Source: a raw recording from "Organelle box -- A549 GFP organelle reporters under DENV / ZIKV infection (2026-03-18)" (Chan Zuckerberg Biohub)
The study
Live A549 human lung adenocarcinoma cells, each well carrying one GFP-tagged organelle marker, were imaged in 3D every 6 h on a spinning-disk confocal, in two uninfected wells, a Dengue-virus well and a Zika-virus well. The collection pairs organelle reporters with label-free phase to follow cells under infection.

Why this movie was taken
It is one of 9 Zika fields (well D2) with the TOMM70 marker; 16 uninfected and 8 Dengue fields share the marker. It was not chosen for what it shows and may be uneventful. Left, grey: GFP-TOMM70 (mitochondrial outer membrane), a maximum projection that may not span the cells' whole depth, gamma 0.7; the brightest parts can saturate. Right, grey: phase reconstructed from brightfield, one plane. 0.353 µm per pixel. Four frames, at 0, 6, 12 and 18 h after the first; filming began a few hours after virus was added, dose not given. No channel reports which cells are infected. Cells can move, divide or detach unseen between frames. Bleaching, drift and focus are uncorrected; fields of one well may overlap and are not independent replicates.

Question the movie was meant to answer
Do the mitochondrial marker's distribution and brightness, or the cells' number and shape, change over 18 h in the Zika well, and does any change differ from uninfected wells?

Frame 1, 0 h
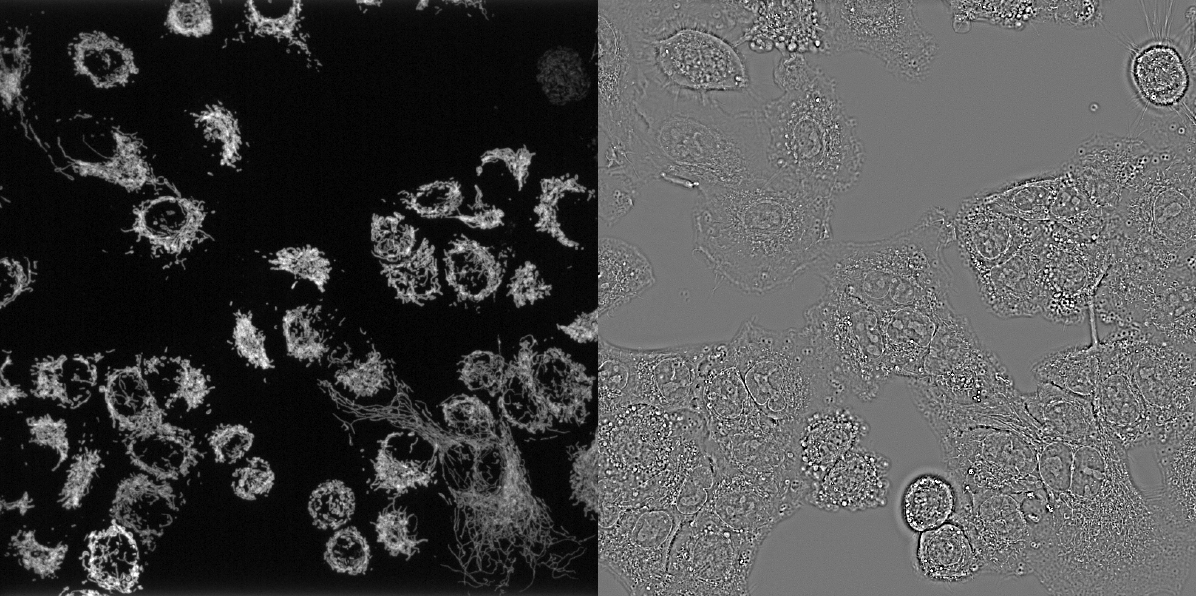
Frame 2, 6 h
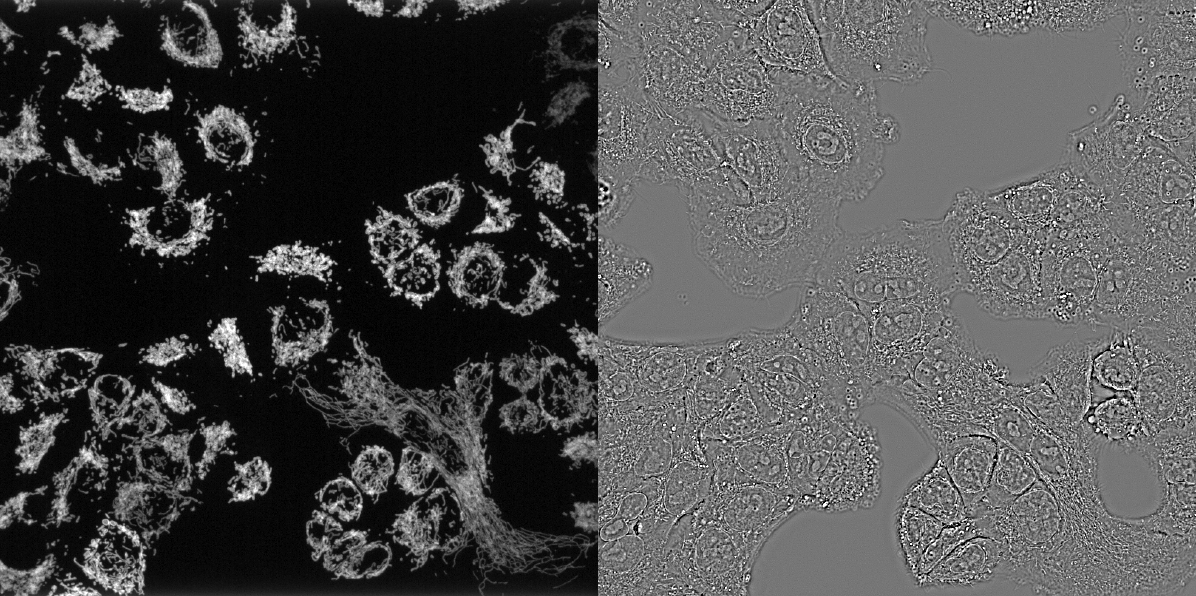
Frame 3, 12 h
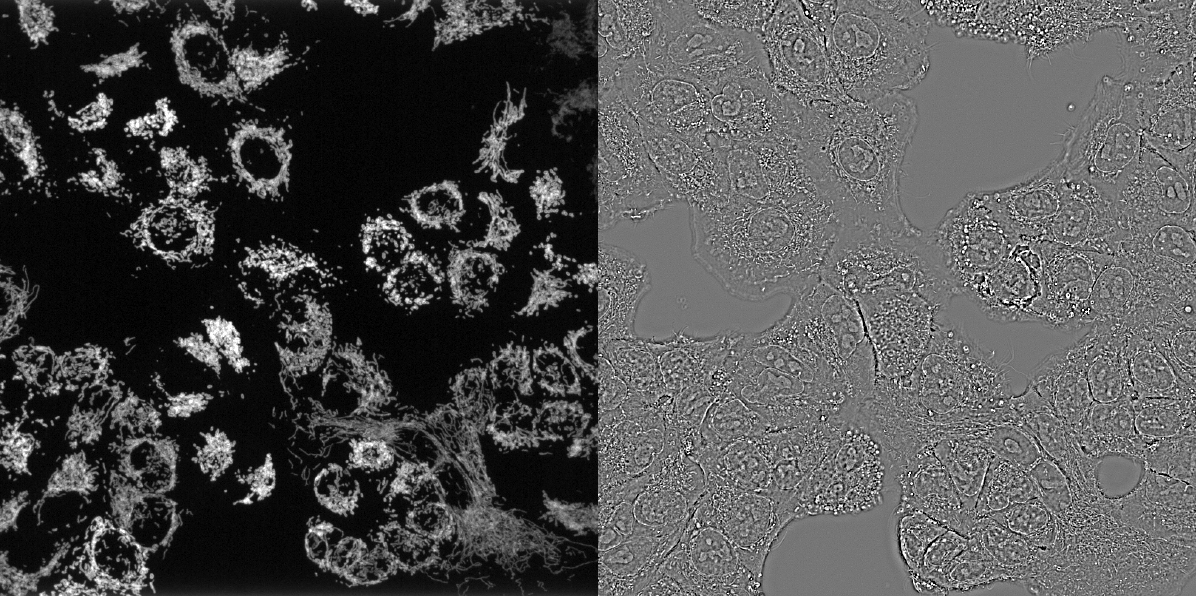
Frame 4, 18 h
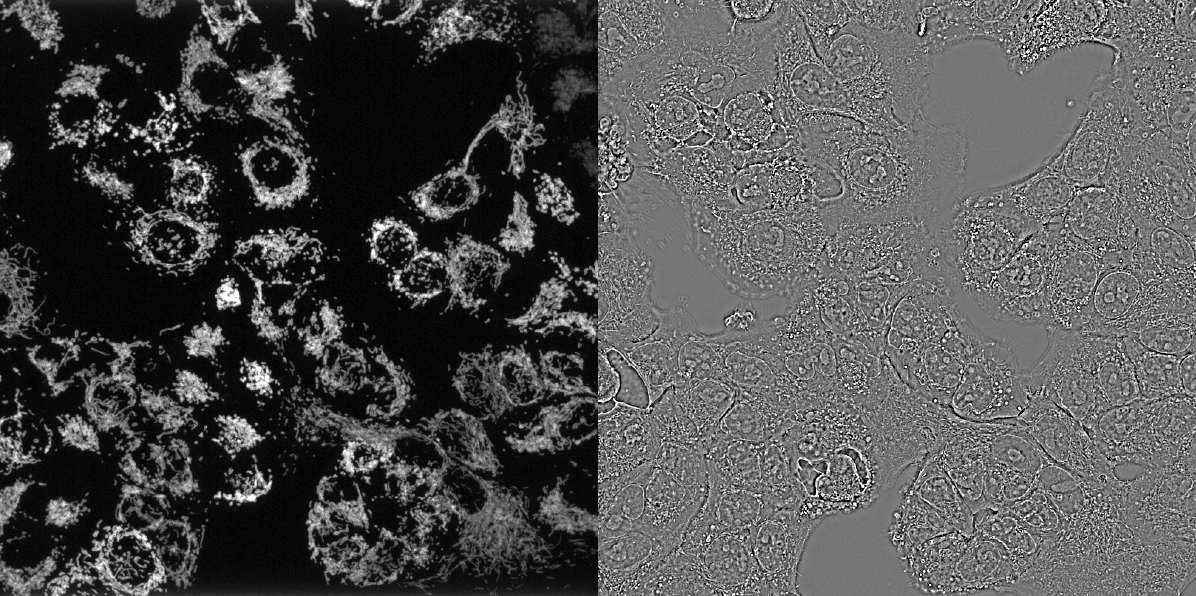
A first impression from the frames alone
Late rise of thick, folded or vesicular cell surfaces while most of the sheet stays attached. Between 12 and 18 h several cells in separate places gain thick refractile contours or become heaps of vesicles, while their neighbours keep spreading. The earlier comparison found refractile area rising 1.6- to 1.8-fold over this interval in three Zika fields, but steady or falling in three uninfected fields. Mitochondrial fragmentation did not clearly separate the wells. The cell surface, or large vacuoles, may therefore show an effect before the mitochondrial network does. Zika-linked ER vacuolation is known from other work. A link here is inference, because there is one Zika well and no infection marker.

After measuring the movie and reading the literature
Late sharp-edged pockets around cells, Zika well
At the last time point, 10 of 27 image tiles from three Zika-well fields showed a cell with a sharp-edged clear pocket or a collapsed, vesicle-filled body, against 0 of 18 from two uninfected fields and 1 of 9 from one Dengue field, but with looser scoring the uninfected fields show pockets too, and nothing shows which cells are infected.

The tests that would tie this change to Zika could not be run: the movies carry no infection, membrane or ER marker, and there is one Zika well. What can be judged is whether the change is there and whether it is commoner in that well.

It is there. Between 12 and 18 h most of the sheet stays attached and spreads, while two upper-left neighbours and a granular cell gain bright and dark outlines, a left-edge cell borders a large clear pocket, and a vesicle heap appears at the left border. Most examples are angular or crescent pockets beside a cell body, poor in mitochondria, rather than thick surfaces or round vacuoles. One plane cannot say whether they lie between, under or inside cells. Some are reversible: a pair pocketed at 6 h is flat at 12 h, and a cell folded at 12 h looks normal at 18 h.

It is commoner at 18 h in the fields opened. In tiles scored before decoding, though after I had seen the full frames, pockets or collapsed cells were in 10 of 27 Zika tiles, 0 of 18 uninfected and 1 of 9 Dengue. Against this, loose scoring adds 2 uninfected tiles, and 5 of 10 smooth-pocket tiles picked from a detector's candidates were uninfected. Strong-contrast area rose 1.23-1.34-fold in Zika, 0.99-1.04 in uninfected, and 1.22 in Dengue: the first reader's direction, not its size. Zika fields are also more confluent, and I counted no nuclei.

That the surface changes before mitochondria is not supported. At fixed thresholds 30 to 60, mitochondrial objects per area rose 1.34-1.83-fold in Zika and 0.93-1.21 in uninfected, and at threshold 40 the rise is present by 12 h in 3 of 3 Zika and 0 of 2 uninfected fields. Stricter or local thresholds narrow this and overlap Dengue; over 12-18 h the local measure does not separate wells. Maximum projection and gamma can alter these counts. Pocketed cells are not consistently the fragmented ones.

Partial rounding or retraction with occasional collapse fits best; I give about 40% that virus contributes and 45% that ordinary gaps in a denser sheet suffice. The nearest paper opened reports rounding of Zika-infected A549 cells from about 24 h after infection; only the finer shape is new here. ER vacuolation is known in other cells, but these shapes match it poorly, and the clearest vacuolated cell is in the Dengue field. No paper accompanies the record. Blind per-cell scoring of all 33 fields, then dsRNA or envelope staining with a membrane dye, would settle it.

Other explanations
1. Ordinary post-mitotic respreading, crowding and intercellular gaps, unequal by chance or density: about 45%. For: the 6 h pair flattens by 12 h; Zika fields are more confluent; smooth gaps in uninfected1_7 at 6 and 18 h. Against: thick-rimmed crescents and collapsed heaps were scored in 0 of 18 uninfected tiles at 18 h. Untested: division history, as frames are 6 h apart.
2. Large ER-derived vacuoles, paraptosis-like: about 10%. For: known for Zika in other cells. Against: most pockets are angular or concave; the clearest many-vacuole cell is in the Dengue field at 18 h. Untested: no ER marker.
3. Cell-in-cell (entosis): under 5%. For: rounded bodies within crescents in the granular cell and two ZIKV_2 cells. Against: no enclosing membrane or inner nucleus demonstrated; one plane.
4. Focus, reconstruction or excerpting: under 5% for the existence of the structures. The phase panel is one reconstructed plane, not a projection or average, so projection cannot create the pockets; reconstruction can exaggerate rims, and one plane cannot place a pocket inside or between cells. Four snapshots cannot separate more frequent from longer-lasting pockets. The GFP maximum projection, gamma and shrinking can merge or split mitochondria and could affect the fragmentation measure.

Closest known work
Nearest, opened at passages: PMC9431523: ZIKV MR766 in A549, MOI 1; impedance falls from about 24 hpi with cell rounding, complete detachment near 60 hpi. Same cell line and virus species, similar class of change; it uses population impedance and low-magnification images, and the passages read describe no pockets. What is left as new is only the finer description of pocketed cells in an attached sheet, with cause untested.
PMC6971992 (opened at passages): review of ER-derived vacuolation and paraptosis-like death (it cites Monel 2017, not opened). Same virus; ER origin is not shown here.
PMC7508361 (opened at passages): vacuolation in ZIKV-infected human myoblasts, EM at 48 h; other cells and time.
PMC7785723 (opened at passages): mitochondrial fragmentation 24 h after ZIKV infection of neural stem cells and SNB-19; same direction, other cells.
PMC9640912 (opened at passages): live ER reporter in dengue-infected U2OS cells; method lead only.
PMC5505699 (not opened, abstract only): mitotic entosis; lead for a rival.

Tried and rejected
Whole-panel contrast and local-variance measures: they also follow cell cover, surface beads and division, so only within-field 12-18 h ratios are interpreted. Smooth-pocket detectors: the first found none; the second did not isolate known pockets, and 5 of the 10 smooth-pocket tiles picked from its sheet were uninfected. Not used as a test, but reported as against the reading. Link of pockets to fragmented mitochondria: two upper-left cells rise from 6.4-6.7 to 14.7-17.7 objects per 1000 px (87th-93rd percentile), but across nine sites percentiles run 0.38-0.93 (median 0.64) and 2 of 9 sites fall from 12 to 18 h; no clear link.

